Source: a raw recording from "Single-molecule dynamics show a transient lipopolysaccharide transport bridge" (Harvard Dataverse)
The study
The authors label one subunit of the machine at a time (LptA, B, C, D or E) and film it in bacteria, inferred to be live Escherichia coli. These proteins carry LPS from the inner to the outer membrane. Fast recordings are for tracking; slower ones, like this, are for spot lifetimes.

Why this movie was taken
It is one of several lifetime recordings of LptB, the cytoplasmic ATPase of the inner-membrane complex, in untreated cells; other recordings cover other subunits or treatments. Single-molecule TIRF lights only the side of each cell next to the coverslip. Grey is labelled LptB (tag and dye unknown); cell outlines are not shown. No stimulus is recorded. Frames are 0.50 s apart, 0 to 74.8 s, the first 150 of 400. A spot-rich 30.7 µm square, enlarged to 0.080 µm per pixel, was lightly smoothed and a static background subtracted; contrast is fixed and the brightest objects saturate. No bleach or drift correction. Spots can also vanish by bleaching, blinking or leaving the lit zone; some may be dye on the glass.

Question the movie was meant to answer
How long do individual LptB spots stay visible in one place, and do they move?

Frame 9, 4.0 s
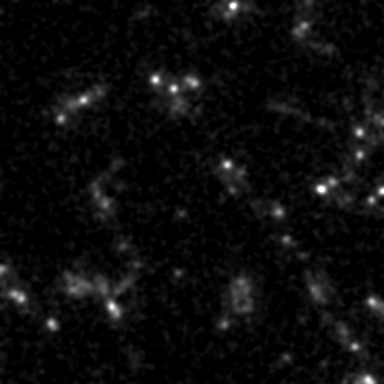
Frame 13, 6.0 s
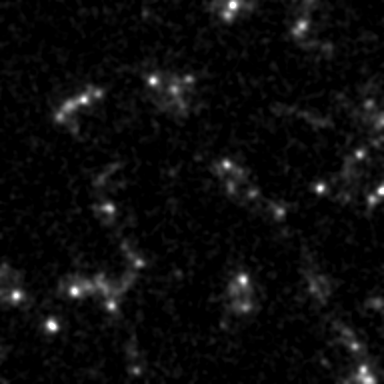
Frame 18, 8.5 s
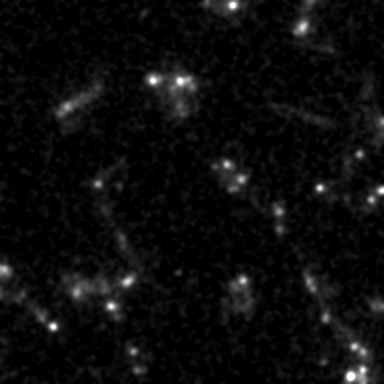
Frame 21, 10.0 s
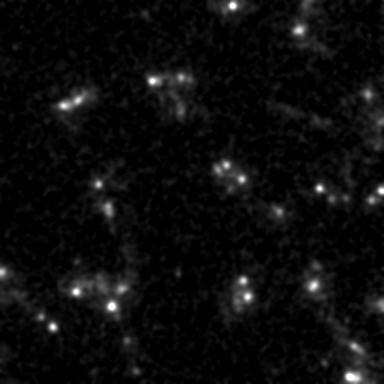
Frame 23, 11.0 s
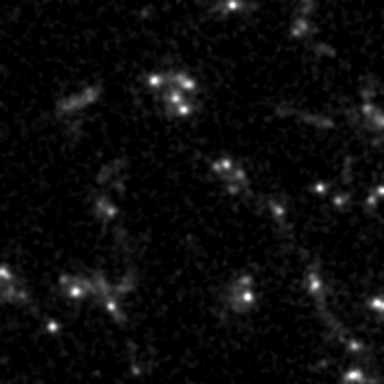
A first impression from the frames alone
One cell-end location is refilled repeatedly, and it contains two sites about 0.4 µm apart. Seen: the edge spot is elongated across two positions at 17 to 21 s, about 0.4 µm apart. The first is then lost. The second is lit near 23 s, about 34 to 38 s, 41 to 54 s and 56 to 60 s, returning to within about 0.1 to 0.2 µm after dark gaps of up to several seconds. Fixed spots elsewhere show no matching shift, so stage drift does not explain the 0.4 µm step. Inference: a lasting receptor, perhaps outer-membrane LptD-LptE or a small group of them, that captures successive LptB complexes. The alternative is one or two labels that blink for seconds. The notes treated most of these as separate events.

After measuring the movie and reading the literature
Transporter spots revisit a cell end, not one spot
Spots of a bacterial fat-transport protein lit up five times near the end of one cell, at three or more clearly different positions and with one probable dye blink, so a single lasting docking site is not shown.

Two tests that the receptor idea needs cannot be run: dye blinking in fixed cells and an LptD marker. The test that can be run, whether stops coincide, came out against one docking point.

The basic events are real, at one cell end in one movie. LptB, part of the inner-membrane engine of the LPS machine, is lit there five times: frames 12-43, 45-50, 69-73, 83-109 and 112-122. During frames 31-43 the spot is elongated, with a dimmer component about 0.4-0.5 um away. At frame 44 the first position is lost; all later stops lie 0.33-0.40 um from it. The median fixed spot moved only 0.25 px, though one of nine moved 1.85 px.

The 'second site' is not one point. The third and fourth stops are 0.21 um apart with nine dark frames between. Among lit spots in six movies, 0 of 386 comparable windows moved that far; a looser tracker gives about 1%, in 2 of 51 tracks. The second and third stops are 0.08 um apart and could share a place. The last returns within 0.02 um after two dark frames, as a blink would. So there are at least three positions.

Whether different molecules arrive is less certain than it looks. Moving spots are seen before two of four starts from dark, but 22 of 69 unlit frames hold a spot in this zone anyway. The best evidence for more than one molecule is a second spot overlapping the fourth stop, whose brightness in frames 99-100 is extrapolated over clipped pixels.

Returning to the same place is common and not special to LptB docking. After gaps of 5-25 frames, the next nearby event was within 1.3 px in 13 of 16 in-cell cases, 11 of 11 intermediate and 16 of 16 haze-free ones. Blinking or glass-bound dye explains the last group most simply. That makes this end unusual for its shifts, not for its returns. The clustering of stops two to four is 0.8-1.7% under one null and 3-10% under another, for a site chosen from 57.

Smoothing, clipping and the 150-frame excerpt limit the analysis. The third-to-fourth shift also appears in frames with no or few clipped pixels, so clipping did not make it.

The nearest paper opened reports LptD islands and immobile outer-membrane proteins, which would allow a patch; another shows dye switching in E. coli. The source paper could not be opened.

Conclusion: several pauses at one cell end, at least one probable blink. Their cause is inferred. A small LptDE patch is possible, about 10%.

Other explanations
1. Labels blinking in place at three or more fixed positions (about 15% for the whole series; about 85% for E4-E5 alone). For: returns within 1.3 px in 16 of 16 haze-free cases. Against: the first reader's one or two fixed labels are too few, since E1, E3 and E4 differ; smears in frames 44 and 50-52 suggest motion. Brightness scaling may misclassify haze-free places.
2. A fixed patch of LptDE 0.1-0.2 um wide, with another place 0.35-0.4 um away (about 13%). For: tight E2-E4 group; LptD islands are published. Against: no OM marker, post hoc site, weak statistics.
3. One point-like receptor refilled (about 3%). Against: E3-E4 0.21 um, 0 of 386 windows. E2-E3 alone could share one.
4. Glass-bound dye, residual drift or other (about 9%). Against: several positions; fixed-spot median shifts 0.25 px or less at the two key steps.

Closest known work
Nearest opened: PMC11912417 (passages). OM proteins and LPS are immobile in E. coli and LptD forms randomly distributed islands. Same: would allow fixed patches where bridges form. Differs: no LptB, no single-molecule docking, no re-use in time. Left as new: only the description of several stops at one cell end, not a mechanism.
PMC11301680 (opened, passages): TMR switches repeatedly in live E. coli, JFX650 does not; mobile molecules in thin bacteria are lost and reappear. Same: ordinary cause of dark gaps. Differs: MutS; the dye here is unknown.
PMC12498426 (opened, passages): in vitro LptB2FGC/LptC; cites Tork et al. 2023; no site re-use in the passages read.
PMC13742822 (opened, short record only): structures; no match.
PMC10842706 (source; tried, would not open).

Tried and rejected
Tests the claim needs. Run: position scatter against in-track wander (against a single point); returns at haze-free places (same-place return is not LptB-specific); arrival before onset (inconclusive); random stops in the end zone (weak and post hoc). Cannot be run: blinking of immobilised dye or fixed cells, LptD co-imaging, frames 151-400.
Rejected: a null from brief localisations, too sparse and contaminated by flickers of the sites; threshold gap counting, fragmented by noise and passing spots; the haze null of a check as proof of docking, since it cannot separate blinking from refilling and its pairs are not independent. My earlier statement that visible arrivals support successive visits is narrowed.
Processing: the clip is smoothed, enlarged 2x, clipped at 255 and excerpted. Smoothing can merge neighbours, and clipped pixels were excluded from fits. E3 to E4 is not a clipping effect: frame 69 (no clipped pixel, but elongated) and frame 73 (4 clipped) fit at x 150.9 and 151.1, frame 83 (none clipped) at x 153.6, before drift correction. No frame averaging was used for positions of single frames.

